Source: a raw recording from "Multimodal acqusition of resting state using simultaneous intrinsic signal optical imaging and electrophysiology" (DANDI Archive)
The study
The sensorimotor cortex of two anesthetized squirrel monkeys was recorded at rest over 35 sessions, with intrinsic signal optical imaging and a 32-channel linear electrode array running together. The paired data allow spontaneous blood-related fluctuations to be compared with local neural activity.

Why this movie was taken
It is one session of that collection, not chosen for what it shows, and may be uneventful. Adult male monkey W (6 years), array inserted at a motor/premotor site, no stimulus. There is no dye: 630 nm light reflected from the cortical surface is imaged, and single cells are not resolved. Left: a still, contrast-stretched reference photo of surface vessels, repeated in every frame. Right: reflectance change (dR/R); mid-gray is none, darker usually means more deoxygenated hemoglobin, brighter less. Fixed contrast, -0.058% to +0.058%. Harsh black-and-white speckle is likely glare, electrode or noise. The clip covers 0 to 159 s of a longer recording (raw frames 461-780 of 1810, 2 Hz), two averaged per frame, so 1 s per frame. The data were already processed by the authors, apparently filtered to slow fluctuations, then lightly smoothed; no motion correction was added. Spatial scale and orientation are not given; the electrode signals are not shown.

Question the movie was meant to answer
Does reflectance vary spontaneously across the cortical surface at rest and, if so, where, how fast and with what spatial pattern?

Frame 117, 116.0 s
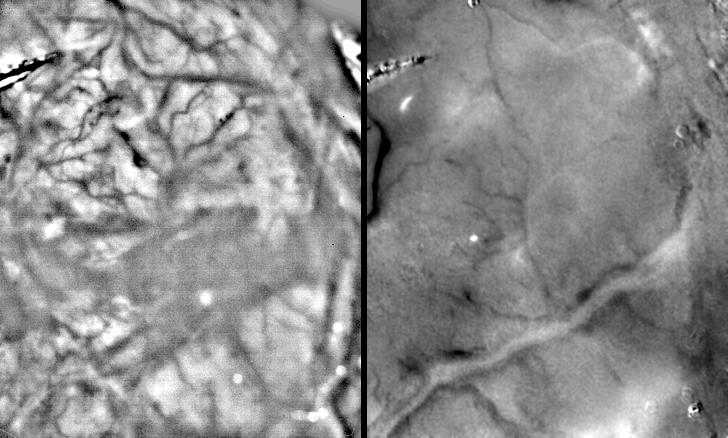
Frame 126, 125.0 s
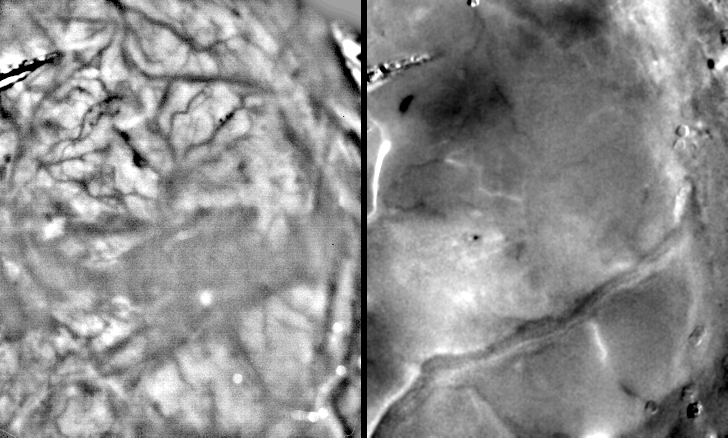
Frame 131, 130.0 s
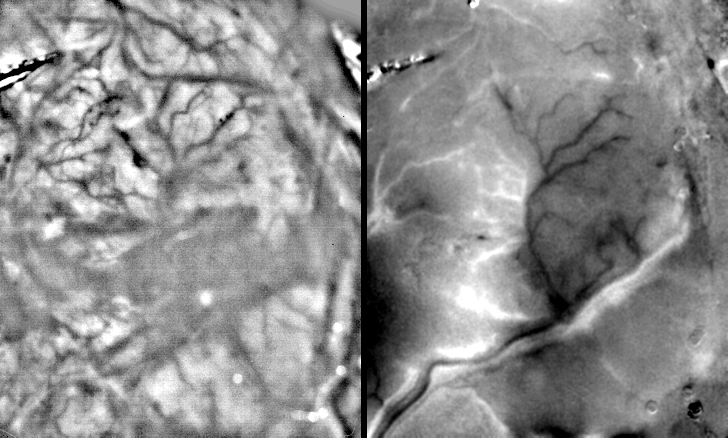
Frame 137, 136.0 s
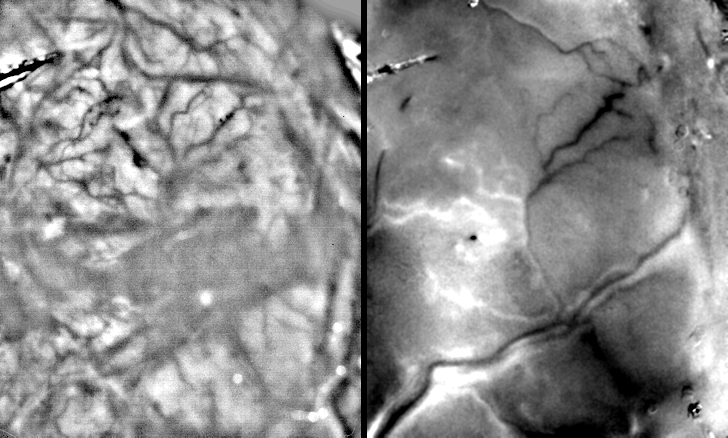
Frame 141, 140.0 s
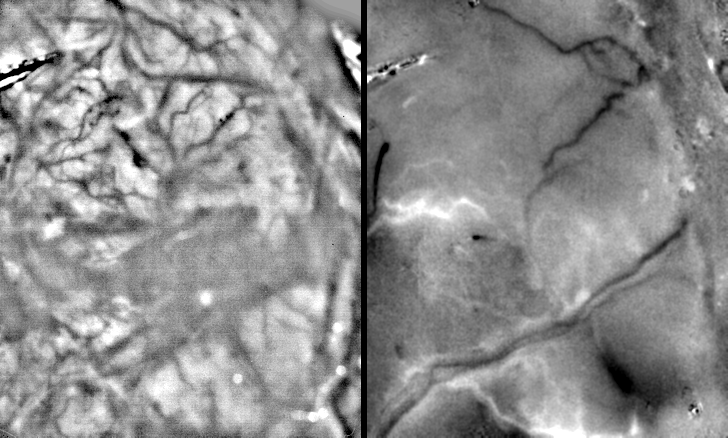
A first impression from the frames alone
Side-by-side light and dark bands in the large vessel continue from different tributaries, as unmixed streams would. Seen in frames: at 128-130 s a dark band runs on from the dark rim entry while a light band runs on from the distal segment, and a light tributary joins from the other side. The tissue bordering each side has a different sign. Established knowledge: flow in such small veins is laminar, so joining streams of different oxygenation can stay separate for some distance. Inference: reflectance may be reporting which bed each stream came from. Paired bands occur through most of the movie, also where no tributary of matching sign is visible, so caliber change or sub-pixel movement remains a serious alternative.

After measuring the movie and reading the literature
Side-by-side bands in a brain surface vessel
In a resting monkey's brain, a wide surface channel shows parallel light and dark stripes, and 3 of 6 side vessels have a matching stripe on their own edge; whether these are unmixed streams of blood or separate neighbouring vessels cannot be told from this recording.

A wide vessel crosses the lower part of the field. In frames 127-133 a dark band leaves the entry of the rim vessel and runs down-left along the upper side, beside a lighter band continuing from the trunk above. The difference is large: -108 against -28 grey units at s=170 in frame 130. Just below the junction, however, the lighter band is below its own mean, and another dark band lies on the lower flank. The light tributary on the other side does not feed a matching lane.

Does each lane follow the vessel on its own side? In 3 of 6 tributaries, when only interior lanes are counted. One more falls on its side without reaching significance, one is significant on the wrong side, and one fails. Random cortical points pass the same test 19% of the time, so 3 of 6 is suggestive (about p=0.09), not decisive. The rim vessel is the clearest case: it matches its lane below the entry (0.66) and not above (-0.01), with frames 116-142 making no difference, yet it also reaches the opposite lane (0.50).

The same vessel appears in one other session of this monkey. There both limbs of the one tributary tested match a narrow lower lane below their entry and none above. The trunk's own lane is lost further down.

Delay is missing. If blood carried the signal, lanes should lag downstream; lags are near zero with no consistent direction, and the rim lane leads its source. Slow filtering weakens this test without removing it.

Rigid motion of the image explains under 2% of the variance, while the same fit recovers injected motion, though the reference is out of focus at the vessel. Symmetric caliber change does not predict three or four lanes of different history. Spread of light from nearby tissue may account for part of the matches at the walls. The serious rival is anatomy: in the other monkey, broad channels of this kind hold several parallel vessels, and a blunt-ended lane here looks like a vessel diving or emerging.

Seen are the bands and their partial match to tributaries. Untested are the cause, the flow direction and whether this is one vein. I put unmixed streams at about 40% and side-by-side vessels at about 30%. Laminar streams in veins are expected from established knowledge. The nearest paper opened, PMC12715225, shows slow signals along draining veins, with no lanes in the passages read. A focused reference, two wavelengths and a dye bolus would decide.

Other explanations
1. Separate vessels side by side in a broad sulcal channel, about 30%. For: the rec_16217869 reference shows a broad, out-of-focus channel with parallel streaks; several parallel or sinuous vessels in 2 of 2 movies of the other monkey; a blunt-ended lane, as of a vessel diving or emerging. It also explains a tributary continuing as its own lane. Against: lane pattern changes at several junctions. A mixture with streams is plausible. Not excluded; the main reference is out of focus here.

2. Light spread or territory-wide tissue signal beside each wall, about 15%. For: 29% of random cortical points (105 of 360) match some interior lane significantly; tissue below the junction correlates at 0.90 (L2) and 0.73 (U3); the partial correlation is weak or negative for U3, U2 and L1; U1, U2 and U3 peak at the strip edge. Against: partial r 0.38 for U1 and 0.47 for L3; the narrow lane in rec_16217869.

3. Caliber change or wall displacement, about 10%. For: paired bands through most of the clip; larger-vessel artefacts, probably from motion, are reported. Against: symmetric caliber change predicts mirror-image edges, not 3-4 lanes of different history; the antisymmetric signal correlates poorly across the U1 junction (r 0.27, -0.04).

4. Rigid motion as main cause, about 5%. Reference gradient explains 0.6-1.5% of variance in the main vessel and 1.0-1.8% in rec_16217869; injected motion is recovered (20% injected, 17% found). Against this dismissal: the reference is defocused at the vessel, and glare spots correlate up to about 0.5 with some bands.

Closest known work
Nearest opened: PMC12715225 (passages), anaesthetised rat cortex with electrodes. Same: slow spontaneous hemoglobin fluctuations, with deoxyhemoglobin in a representative animal aligned with the main draining veins. Differs: the passages read describe no lanes within a vein. What is left as new: lanes inside one wide channel, some matching the tributary on their own side.
PMC6099526 (passages opened): human cortex, slow oscillations in distinct regions, small vessels taking part in only one. Differs: no side-by-side lanes; warns of artefacts in larger vessels, probably from motion.
PMC11931294 (not opened, abstract opening only): large cerebral vein responses in mice; no streams in the text shown.
From memory, an unverified lead: laminar filling of retinal veins in fluorescein angiography and red and blue streams in cortical veins at surgery. Searches 23-25 and 28-32 and 35 found no open paper showing this in resting intrinsic-signal imaging.

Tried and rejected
Rigid motion by reference gradient, with positive control: too small. Glare and electrode as motion monitors: up to about 0.5, inconclusive. Non-negative mixing of seven sources: no clean lanes. Fixed near-wall lanes: only U1 reliable. Local delay as a sign of flow: none consistent. Lane boundaries in the same vessel in two sessions: profiles agree at 3 of 5 positions (0.55-0.70), not at 2 (0.02, 0.10). Interior-only lanes with random sources: 3 of 6 against 19% by chance; moving the window by 15 px flips the side for U1 and L2 at one setting. An earlier draft counted six of seven sources on the predicted side; the interior test narrows this.

Processing: light spatial smoothing and two-frame averaging cannot create narrow opposite-sign lanes (inference). The authors' slow filtering limits independent samples and can blur lead and lag, so the missing delay is weak evidence. Any global-signal removal, which is not documented, could make opposite signs. The clip is 320 of 1810 raw frames, so the counts hold for this excerpt only.

